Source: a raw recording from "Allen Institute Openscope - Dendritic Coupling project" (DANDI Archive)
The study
The authors image awake, head-fixed mice, free to run on a wheel, to ask whether coupling between distal apical dendrites and cell bodies of cortical pyramidal neurons depends on how well visual input matches predictions. Mice were habituated to Gabor-patch sequences and natural movies, whose patterns were violated in later sessions.

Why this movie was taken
It is one recording of many, not chosen for what it shows, and may be uneventful. Female mouse 621603 (Rbp4-Cre;Camk2a-tTA;Ai93, 166 days old), posteromedial visual area. Layer 5 pyramidal neurons express GCaMP6f (grey, brighter when calcium rises). Two planes were imaged simultaneously by two-photon mesoscope: left, nominal 15 µm deep, aimed at apical dendrites; right, 265 µm, aimed at cell bodies. A bright cell can ghost at the same spot in the other panel (crosstalk). Blank screen 0 to 9.9 s; then regular Gabor sequences without violations to 44.4 s (four 0.3 s images, then 0.3 s blank, repeating every 1.5 s). Mean running speed is recorded as 0 throughout. Motion-corrected and denoised by the authors; 3 raw frames (10.7 Hz) averaged per frame, about 0.28 s each, blurring fast events; 160 frames from a longer session. Contrast is fixed but separate for each panel, gamma 0.7. Scale not recorded; orientation uncertain.

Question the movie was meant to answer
What activity, if any, appears in each plane during blank screen and Gabor sequences, and how does it compare between planes and periods?

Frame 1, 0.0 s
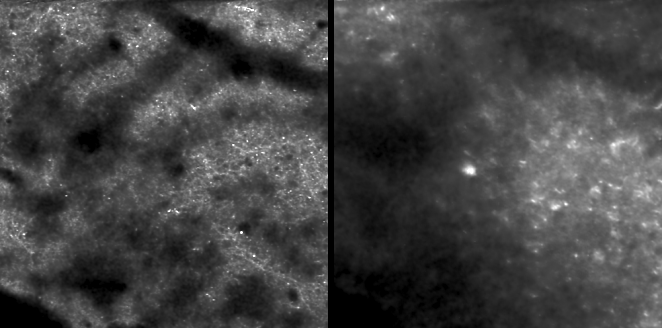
Layer 5 pyramidal neurons span both planes of this cortex: each sends an apical dendrite from its deep cell body up to layer 1, where it branches into a tuft. In other work, feedback from higher areas and thalamus lands largely on tufts, while the basal dendrites near the soma receive much of the feedforward drive. Tuft calcium can come from back-propagating spikes or local dendritic spikes, so comparing the planes probes how tightly the two compartments are coupled, here before any prediction is violated. GCaMP6f reports calcium entry, but not its source.

In the superficial plane, fine processes and puncta form a dense mesh, consistent with intermingled tuft branches cut in cross-section; unlabelled vessels and their shadows interrupt it. In the deeper plane, signal is patchier: one compact, very bright profile, probably a soma or thick dendrite, lies beside a field of small spots, short segments and hazy neuropil. Few profiles look like clear round somata, so many may be apical trunks or branches passing through.

The mouse is stationary before a blank screen, so any activity now would be ongoing rather than Gabor-driven. One frame cannot separate active calcium from high resting GCaMP6f; brightness here is only a baseline.

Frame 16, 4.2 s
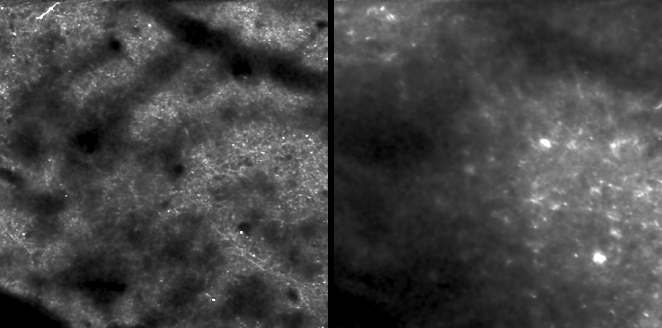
Individual layer 5 neurons are firing sparsely and at different times while the screen is blank, so this activity is ongoing rather than Gabor-driven. In the deeper plane, the profile that was bright at the start loses about two thirds of its excess signal within 1.4 s and becomes a faint spot. Its opening brightness was therefore the tail of a calcium transient, not a resting baseline. A second profile lights up by 2.2 s, peaks near 2.5 s and fades. A compact profile in the separate bright patch flares at 3.6 s and dims by 4.2 s, when two others are lit. Each probably reflects a brief burst of spikes, with calcium clearance and GCaMP6f kinetics setting the slower decay. Whether they are somata or thick apical trunks remains unclear.

In the superficial plane, one short branch brightens near 2.2 s and is dim again by 2.8 s. A longer branch over the separate patch begins to light at 3.6 s, is brightest along its length at 3.9 s and is already waning at 4.2 s. Its elongated shape does not match the compact patch profile beside it, so it is not a ghost. Their shared timing and place make one cell possible, but a single coincidence proves little; back-propagation and a local dendritic spike both remain open.

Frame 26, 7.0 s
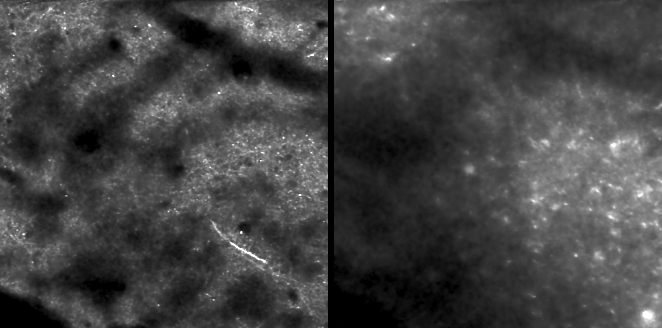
Layer 5 neurons continue their sparse ongoing firing on the blank screen. One of the two deep profiles lit at 4.2 s fades quickly and the other peaks at 4.5 s before falling, as expected for GCaMP6f after brief spiking. A neighbour is lit at 4.5 to 4.7 s and gone by 5.6 s, and another brightens modestly near 5.6 s. After relative quiet, a profile at the field's edge and one in the separate bright patch are lit at 7.0 s.

In the superficial plane, the earlier branch fades while several scattered segments light together at 4.7 s and largely fade by 5.0 s; they could belong to one tuft or several. At 7.0 s a long branch brightens along much of its length, so calcium entry extends well beyond a single spine, fitting a back-propagating or regenerative dendritic event.

A compact, star-shaped superficial spot over the patch is lit from 4.5 to 5.6 s. It has a small deep match at the same position, probably crosstalk. A thin deep process nearby also lights faintly along its length at 4.7 to 5.0 s; nothing superficial shares its shape, so this part is not a ghost and the two could be compartments of one neuron. The patch profile's 7.0 s event comes with no branch lighting above it.

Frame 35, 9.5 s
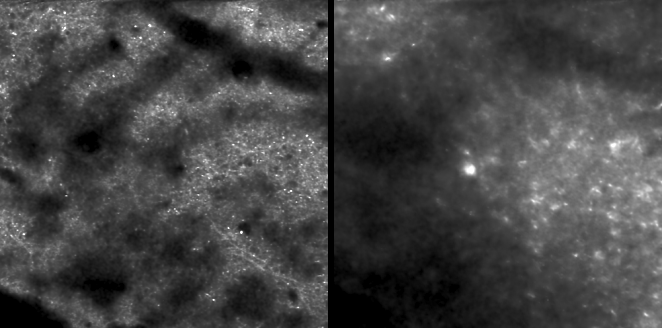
Ongoing firing continues to the end of the blank period, with a lull between two bouts. The branch lit at 7.0 s dims by 7.3 s and is near baseline at 7.8 s, and the deep profile at the field's edge fades over the same time. Their similar decay fits clearance after a brief event, but does not show that they belong to one cell. At 7.3 s, short segments beyond the large vessel are lit in the superficial plane and then fade by 7.8 s, so separate branches peak at different moments.

Both planes are quiet from 8.4 to 8.9 s. By 9.5 s a rounded deep profile, which had been losing a faint glow since 7.0 s, flares strongly, probably from a new spike burst. A small adjacent spot brightens with it, perhaps its own dendrite, and the profile in the separate patch reactivates. No superficial branch lights comparably. The tuft may have stayed quiet, but it could equally lie outside the thin plane imaged.

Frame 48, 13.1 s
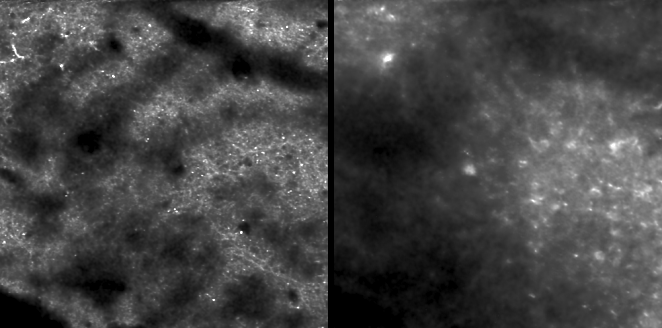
Gabor onset at about 9.9 s brings no field-wide rise in either plane; activity stays sparse. The rounded deep profile was already flaring on the blank screen, so the Gabors did not start that event, although it stays near its peak from 9.8 to 10.6 s, suggesting continued spiking before decay to a faint glow by 12.0 s. A second deep profile, tapered and within the bright neuropil, is lit from 10.1 to 11.2 s. It starts to rise at about the moment of onset, so its link to the first images cannot be told from chance. A short deep segment and a superficial one brighten at 12.3 to 12.6 s, then dim.

At 12.8 s, about when the third sequence starts, the profile in the separate patch begins to flare, and superficial branches and puncta around the overlying region rise with it; both peak at 13.1 s. The superficial branches are long, one of them forked, and have no matching deep shape, so crosstalk does not explain them. This is the best candidate yet for soma or trunk and tuft activating together, probably by back-propagating spikes or a dendritic spike. The profile's weaker event at 9.5 s lit no branches, perhaps because stronger bursts invade the tuft better.

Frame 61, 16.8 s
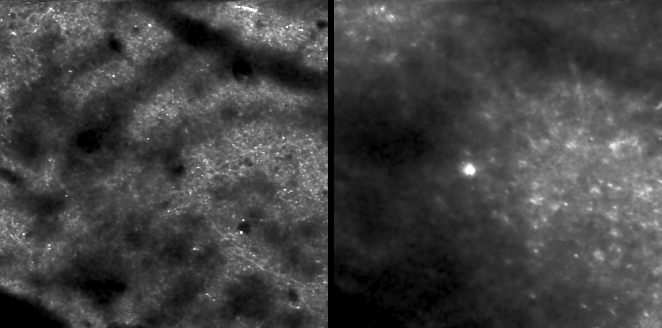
Layer 5 activity remains sparse and passes between different cells or branches, with no common response to each Gabor sequence. After the joint event at 13.1 s, the superficial branches are near baseline by 13.7 s, when the deep profile still keeps over a third of its rise; it is close to baseline after 14.0 s. Thin branches probably clear calcium faster because of their high surface-to-volume ratio, though a smaller rise would also vanish sooner.

At 14.0 to 14.5 s the small spot beside the rounded deep profile lights strongly while that profile rises only slightly; at 16.5 to 16.8 s the profile flares without the spot. This dissociation weakens my earlier idea that the spot is its dendrite, so they may be separate cells, although a branch can also be active without its soma.

A superficial branch lights in the same frames as the spot, peaking with it at 14.2 s, and another beyond the large vessel rises with the rounded profile from about 16.2 s. Neither lies over its deep partner, and an obliquely rising dendrite could explain that, so these are candidate pairings, not proof of coupling. The spot's event falls near the inter-sequence blank and the profile's flare begins in the third image, suggesting no shared phase preference.

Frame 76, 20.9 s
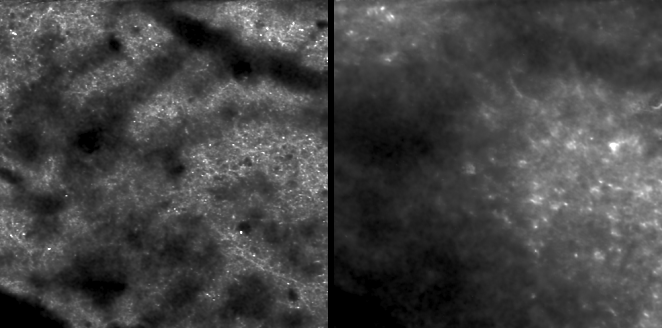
The rounded deep cell's burst ends, and its calcium falls steeply by 18.2 s and then tails off. As it dims, a ring around a darker centre emerges from 19.6 s, the pattern expected when GCaMP6f is excluded from the nucleus. This profile is therefore very probably a cell body rather than a thick trunk.

Activity passes to the tapered deep profile that was also lit just after Gabor onset, perhaps a pyramidal soma or a trunk at a branch point. It brightens from 18.2 s, peaks at 18.4 s and loses most of that rise by 19.0 s. A weaker glow then persists, with a small rebound at 20.9 s. This fits one brief burst followed by occasional spikes rather than sustained strong firing. Its two events began at different points in the Gabor cycle. A thin curved neurite at the edge of the bright neuropil also brightens faintly along its length from 19.6 s, its source cell unknown.

In the superficial plane, the branch beyond the large vessel fades over about a second, and only a few puncta flicker, including one near 20.1 s. The deep activity thus has no clear tuft counterpart here, although its tuft may lie outside the imaged plane.

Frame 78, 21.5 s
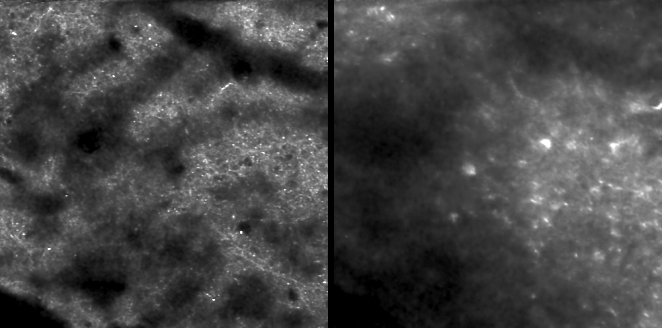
Several layer 5 neurons become active almost together late in a Gabor sequence, the densest deep-plane activity since 13.1 s. A compact profile in the bright neuropil lights at 21.2 s, around the third-to-fourth image transition, and brightens further by 21.5 s. By then the rounded cell, a small spot near it, and a curved process at the field's edge with its surrounding neuropil have also risen. The staggered onsets suggest shared network drive or chance overlap rather than one cell. The tapered profile meanwhile fades, consistent with its spiking having slowed.

The rounded cell's previous flare, from 16.5 s, also began in the second half of a sequence, which hints at a preference. However, it flared on the blank screen and skipped most sequences, so two coincidences prove little.

In the superficial plane, a short branch below the large vessel lights along its length at 21.5 s, with another segment elsewhere. No deep profile matches that branch's shape at the same spot, so crosstalk is unlikely. Its timing fits back-propagation or a local dendritic spike, but its parent cell remains unknown. The branch beyond the vessel that rose with the rounded cell's previous flare stays dark.

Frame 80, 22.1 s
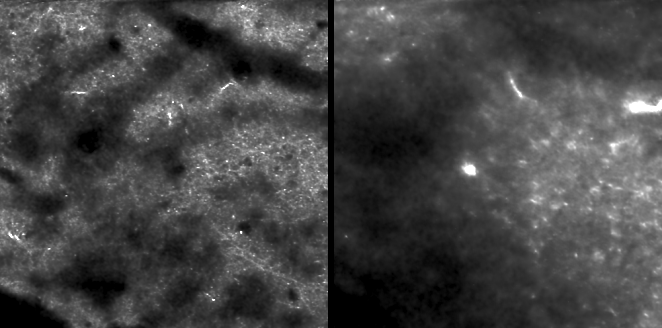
Layer 5 activity splits between cells that stop after a brief burst and cells still accumulating calcium. The compact profile in the bright neuropil loses most of its signal by 21.8 s, as does the small spot near the rounded cell. The rounded cell instead flares and stays bright at 22.1 s, implying continued spiking. At the field's edge, a thick body joined to the curved process fills with signal, so what I called surrounding neuropil at 21.5 s was probably largely this soma or thick dendrite. The thin curved neurite re-brightens along its length in two steps.

The superficial plane becomes busier slightly later. The branch below the large vessel peaks at 21.8 s and remains lit, while a separate straight branch and a group of short parallel segments, about half risen at 21.8 s, are bright by 22.1 s, when another cluster of segments also appears. None of these matches a bright deep shape. A separate faint superficial glow at the edge cell's own position rises and falls with it and is probably its ghost, so crosstalk is present but weak. Back-propagation or shared input could explain the rest of the overlap. Because activity builds through the inter-sequence blank, the next sequence's first image cannot have started most of it.

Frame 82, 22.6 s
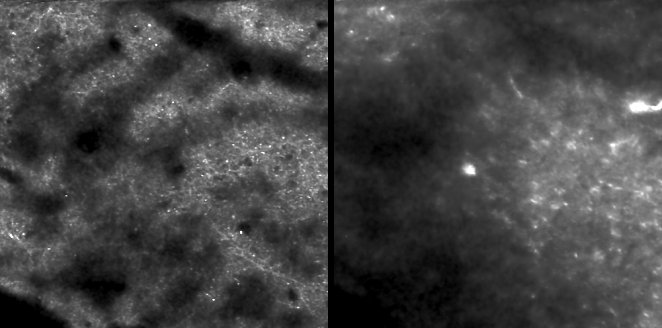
The burst is ending, and layer 5 compartments lose their calcium signal at different rates. In the superficial plane, the branch below the large vessel, the straight branch and the neighbouring cluster of segments dim by 22.3 s and are near baseline by 22.6 s. The short parallel segments behave differently: they hold their peak to 22.3 s and keep more than half of it at 22.6 s. The deep curved neurite holds most of its signal to 22.3 s, then drops. The rounded cell declines more slowly, and the edge cell stays very bright, though the glow around its body shrinks. Its display is saturated, so its true decay is hidden, but it is probably past its peak.

Most thin processes clear before the bulky cells, as after 13.1 s. That fits their higher surface-to-volume ratio, but smaller initial rises or continued somatic spiking could produce the same order. The lasting parallel segments show that thinness alone does not set the time course; renewed calcium entry there is likely. The decline spans roughly the first three images of a new sequence, with no visible new recruitment in either plane, so these Gabors did not renew the burst.

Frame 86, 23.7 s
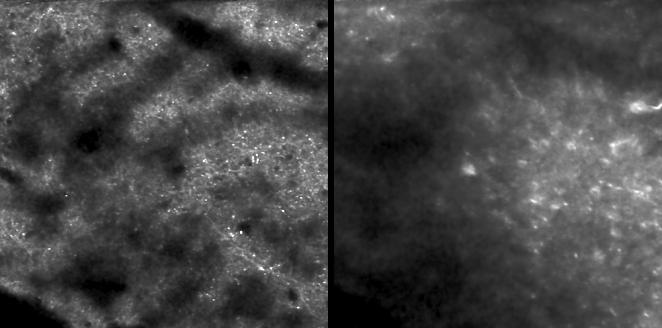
Layer 5 activity now passes mainly to tuft branches while the strongly active deep cells recover. In the deep plane, the curved neurite returns close to baseline, the rounded cell falls steadily, and the edge cell dims enough to show that it is well past its peak, though its attached process stays bright. This slow decline fits calcium extrusion and GCaMP6f kinetics after a sustained burst. The deep plane is not silent: a small profile near the field's edge lights briefly at 23.2 s.

In the superficial plane, a tight cluster of short segments begins to light by 23.2 s, near the inter-sequence blank, and is bright at 23.5 to 23.7 s. Puncta along a separate oblique branch then flare at 23.7 s, early in the next sequence. No deep flare occurs at these positions, so crosstalk is unlikely. The cluster may be one tuft's branches crossing the plane, or neighbours sharing input. A local dendritic spike is possible, but spikes from somata outside the imaged deep plane would look the same. The cluster's onset precedes this sequence's first image.

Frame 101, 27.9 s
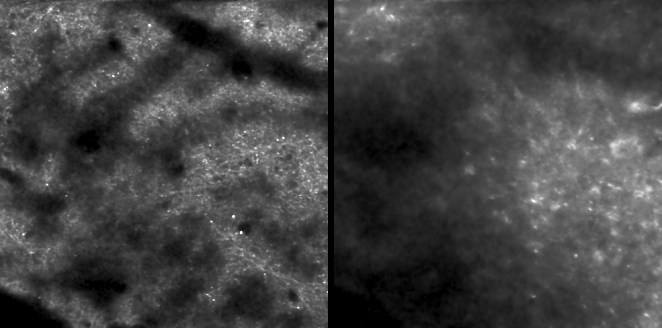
Two previously active layer 5 cells fire again, one after the other, before both planes quieten. The rounded cell, still dimming at 23.7 s, is very bright by 24.3 to 24.6 s, then decays to a faint trace by 27.9 s. The small spot beside it flares too at 24.3 s, having stayed nearly silent during the cell's previous burst. The edge cell and its process re-brighten from 24.9 s and peak near 25.4 s as the rounded cell fades, so their bursts are not locked together. At 26.0 to 26.5 s two compact profiles in the bright neuropil flare briefly, and a profile in the separate patch follows at 26.8 s.

The rounded cell's flare again begins late in a sequence, as from 16.5 and 21.2 s. This strengthens the hint of phase preference slightly, but it still skips most sequences, including the next.

In the superficial plane, the tight cluster and oblique-branch puncta fade by 24.6 s. The branch beyond the large vessel starts to rise with the rounded cell at 24.3 s and peaks at 25.1 s. It also rose with that cell from 16.5 s, yet stayed dark when the cell was equally bright at 22.1 s. They may be one cell whose bursts reach this branch only sometimes, or separate cells that overlap by chance. Another segment there lights at 24.9 to 25.4 s with the edge cell. After 26.8 s only small flickers remain, so ongoing Gabors alone do not sustain strong firing.

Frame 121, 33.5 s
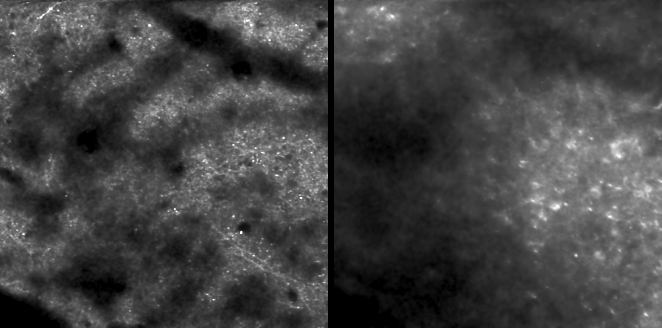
A superficial dendritic branch is repeatedly active while most deep profiles stay quiet. The branch, over the separate patch and faint at 27.9 s, rises from 29.3 s, peaks along its length at 29.6 s, falls to a weak glow by 30.4 to 31.6 s, then brightens again to a higher peak at 32.7 s and is fading at 33.5 s. Thin branches cleared within about a second in earlier bouts, so this time course shows renewed calcium entry rather than one slow decay.

This is the same branch that lit at 3.6 to 4.2 s, when a compact patch profile beside it flared. Now that profile and its bright neighbours barely change, so the branch can be active without a visible deep partner, and crosstalk is excluded. Local dendritic spikes are possible, but back-propagation from a soma outside the imaged plane would look the same, and in other work most tuft events in layer 5 neurons coincide with somatic ones (PMC6974354).

In the deep plane, brief flares occur in the bright neuropil at 29.6 s and at the field's edge at 31.6 s. The edge cell's body returns near baseline by 30.7 s, while its attached process stays visible. By 33.5 s, near a fourth image, a compact profile and part of a ring-shaped one brighten in the bright neuropil, probably new, modest firing. The branch's activity spans several sequences without following their rhythm.

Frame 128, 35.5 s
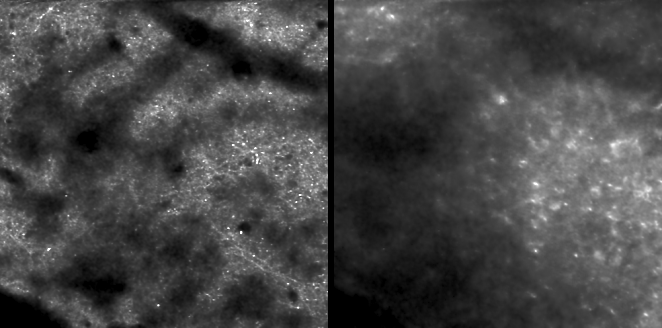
Layer 5 activity passes to new compartments in brief, separate events. The ring-shaped and compact deep profiles dim by 34.1 s, as expected after modest firing, and the repeatedly active superficial branch also fades. A thin process beside the separate deep patch then brightens along its length, most clearly at 34.6 to 34.9 s, and subsides by 35.5 s. Calcium rose there after the overlying branch had faded, so those two do not look like one shared event.

In the superficial plane, the compact star-shaped spot over that region is lit from 34.6 to 35.2 s, rising and falling with the deep process. The same spot and a process in the same place lit together at 4.7 to 5.0 s. Their shapes differ, so crosstalk does not explain the process, and the repeat makes them the best candidate so far for linked compartments of one neuron, or for two neurons with shared input. A tight group of short segments in the dense mesh brightens at 34.9 s and peaks near 35.2 to 35.5 s. A small deep profile also brightens at 34.9 s, but elsewhere, so chance could explain the timing.

At 35.5 s another deep profile at the neuropil margin flares abruptly. A new sequence has only just begun, making its first image an unlikely trigger, and no similar shape lights superficially.

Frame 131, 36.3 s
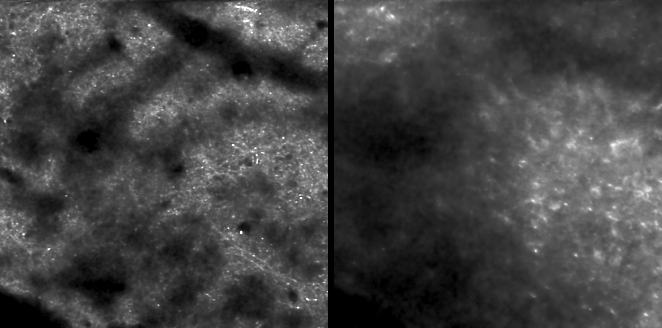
Layer 5 firing again hands over from deep profiles to a superficial branch. The profile at the neuropil margin stays bright to 35.8 s, dims by 36.0 s and is near baseline at 36.3 s, so it probably fired one brief burst. A compact spot in the bright neuropil fades from 35.5 s, while another farther along the margin peaks at 35.8 to 36.0 s and then drops. Their offset peaks suggest separate cells or trunks.

In the superficial plane, the tight group of short segments has dimmed only partly by 36.3 s, while a short branch over the separate deep patch fades. At 36.3 s, around the third-to-fourth image transition, a branch in the tissue corner cut off by the large vessel lights abruptly along much of its length. The deep plane stays dark there, ruling against crosstalk. This is the branch that rose with the rounded cell from 16.5 and 24.3 s, but that cell is now at its faintest. Either the branch belongs to another neuron, or it can be driven without visible somatic calcium; a local dendritic spike and back-propagation from a soma outside the plane both remain possible.

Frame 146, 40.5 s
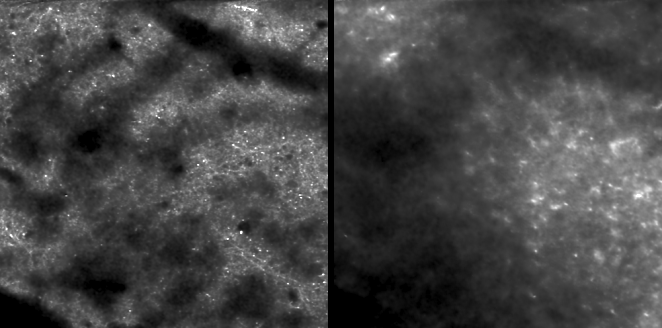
Layer 5 firing stays sparse and moves between deep cells, first in the bright neuropil and its margin and then in the separate patch. A rounded pair deeper in the bright neuropil peaks at 37.4 s and a compact margin profile at 37.7 s; both are nearly back to baseline at 38.5 s, so each probably fired one brief burst. By then a compact profile in the separate patch has lit, with weaker signal around it. It fades by 39.1 s, and at 40.5 s a larger neighbour flares strongly, which points to separate cells or trunks within this patch. That neighbour is at the position of the 13.1 s profile, and its shape is similar.

In the superficial plane, short segments in the dense mesh fade between 36.9 and 37.7 s, as the short parallel segments at the field's edge light again. The branch in the vessel-bounded corner, fading since 36.6 s, re-brightens from 39.7 s, before the patch cell fires, and lies far from it. Unlike at 13.1 s, no branches light over the patch, although the deep flare is approaching the same brightness, so strong activity there does not reliably come with visible tuft calcium. In other work, about 40% of somatic events in layer 5 neurons fade before reaching the tuft (PMC6974354), and a different neuron at this spot is also possible. These flares fall at different points in the Gabor sequence, again showing no shared phase.

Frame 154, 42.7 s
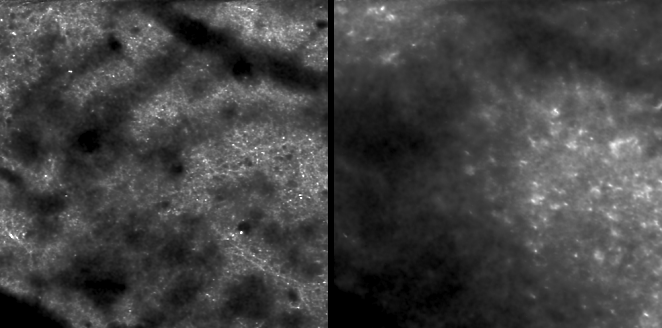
Layer 5 neurons keep firing one after another in brief, separate events, with no shared response to the Gabors. The patch cell peaks at 40.8 s, nearly as bright as at 13.1 s but again with no branches lit above it, drops steeply by 41.1 s and then tails off, so its spiking probably stopped around then. A deep profile near the far edge of the neuropil brightens from 40.8 s, peaks at 41.1 s and is fading by 41.6 s. A small margin profile rises at 41.3 s, before the next sequence, peaks at 41.6 s and is nearly gone by 42.5 s. Part of an angular, ring-like profile brightens slightly at 42.5 s, and another compact profile flares at 42.7 s, in the inter-sequence blank.

In the superficial plane, the vessel-bounded branch stays bright until about 41.6 s and is near baseline only at about 42.7 s. It has therefore been lit for over two seconds, much longer than the single branch events elsewhere, which implies repeated calcium entry across more than one sequence. A short branch beside a small vessel lights at 41.3 to 41.6 s. The short parallel segments at the field's edge light at 40.8 s and again at 42.5 s. None overlies a matching deep flare, which argues against crosstalk but leaves the parent cells unknown.

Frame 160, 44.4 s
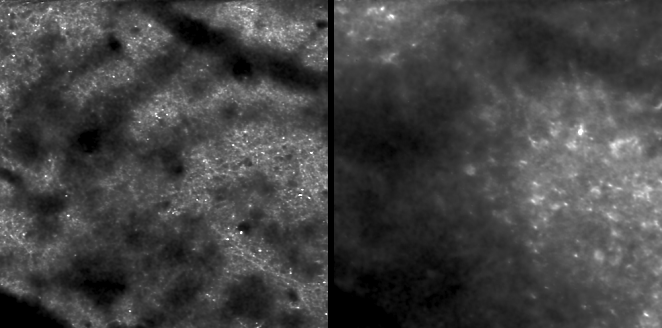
Layer 5 neurons end the recording as they began it, with brief, separate calcium events. The deep profile flaring at 42.7 s is nearly dark by 43.3 s. By then a margin profile that began rising at 43.0 s peaks, only to fall near baseline by 43.9 s. Such fast clearance suggests a few spikes, perhaps in a trunk rather than a soma. The rounded cell, almost silent since 27.9 s, rises modestly at 43.6 s, peaks at 43.9 s and fades. This weak event again begins in the second half of a sequence, as its three stronger Gabor-period flares did. Another compact profile flares at 44.4 s, around the final inter-sequence blank.

In the superficial plane, the 42.7 s segments fade by 43.3 s, several scattered puncta light together at 43.9 to 44.1 s, and other puncta in the mesh brighten by 44.4 s, without clearly matching the deep flares.

Sparse activity therefore occurs in both planes during blank screen and Gabors, without a visible shared onset response or consistent phase across cells. Overlaps such as 13.1 s suggest coupling, but untraced processes cannot establish it.

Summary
Layer 5 pyramidal neurons carry signals between deep cell bodies and superficial tufts, and GCaMP6f reports the calcium that spikes or dendritic events admit. Here, firing was sparse and passed among cells and branches. On the blank screen (0 to 9.9 s), single deep profiles and superficial branches lit and faded, ending with a rounded cell's flare at 9.5 s. Gabor onset caused no field-wide rise. At 13.1 s a deep profile in the separate patch and branches around the overlying region lit together. The densest episode, 21.2 to 22.6 s, recruited several deep cells and superficial branches. Most branches cleared first, while the edge cell stayed very bright and fired again from 24.9 s. Between 29.3 and 33.5 s one superficial branch was repeatedly active with little deep activity beneath it, and from 39.7 to about 42 s another stayed lit. Brief, scattered events continued to 44.4 s. Ongoing network activity probably drove much of this, but individual Gabor responses cannot be excluded.

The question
The movie answers partly. Both planes show sparse, asynchronous calcium events during blank screen and Gabors. Counting clear local brightenings, the deep plane had about 2.2 per second on the blank screen and 1.8 during Gabors, the superficial plane about 2.4 and 1.7, so the Gabors did not raise activity. Events were spread over the sequence without a significant preferred phase in either plane. The largest episodes came during Gabors (13.1 and 21.2 to 22.6 s), but the blank period was much shorter. Deep events are mostly compact profiles, a few very bright and lasting seconds; superficial events are branches, segment groups and puncta, mostly clearing within about a second. Some activity coincided across planes, most convincingly the branches and patch profile at 13.1 s, and a star-shaped superficial spot with a thin deep process that lit together twice (4.7 and 34.6 s). Other events lacked a visible partner. Without traced dendrites, coupling remains unresolved, and separate contrasts prevent comparing amplitudes between planes.

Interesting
1. The rounded cell's three strong Gabor-period flares, and a weak one at 43.6 s, all began about 0.6 to 1.1 s into a sequence, during or around the third and fourth images. It might prefer those images, but it skipped most sequences, also fired on the blank screen, and was singled out after the fact. Confidence is low. Averaging over many sequences, with shuffled image order, would test this.

2. The same compartments paired only sometimes. A deep profile at one spot in the patch flared almost equally at 13.1 and 40.8 s, but branches above it lit only at 13.1 s. A branch over the patch lit beside a deep flare at 3.6 to 3.9 s, then twice without one (29.6 and 32.7 s). The vessel-bounded branch rose with the rounded cell from 16.5 and 24.3 s, not at 22.1 s, and lit at 36.3 s while that cell was quiet. In mouse primary visual cortex, almost all tuft events were seen in the soma too, while about 40% of somatic events did not reach the tuft, and GCaMP6f detects weak somatic firing poorly (PMC6974354). Unseen somata are therefore at least as likely as local dendritic spikes. The timings are fairly certain; which parts belong together is not. Sparse labelling, with each tuft traced to its soma and both imaged, would settle it.

3. Few deep profiles look like somata; the rounded cell showed the clearest ring with a dark centre as it dimmed (from 19.6 s), and many brief flares may come from apical trunks. A recording of this dataset from another mouse at nominal 343 µm shows many rounded cell bodies, and an earlier study of this mouse line recorded layer 5 somata of primary visual cortex at 375 µm (PMC10192216), so 265 µm may be shallow. If so, the planes often compare trunk with tuft. Confidence is moderate. A structural z-stack with a nuclear marker would identify each profile.

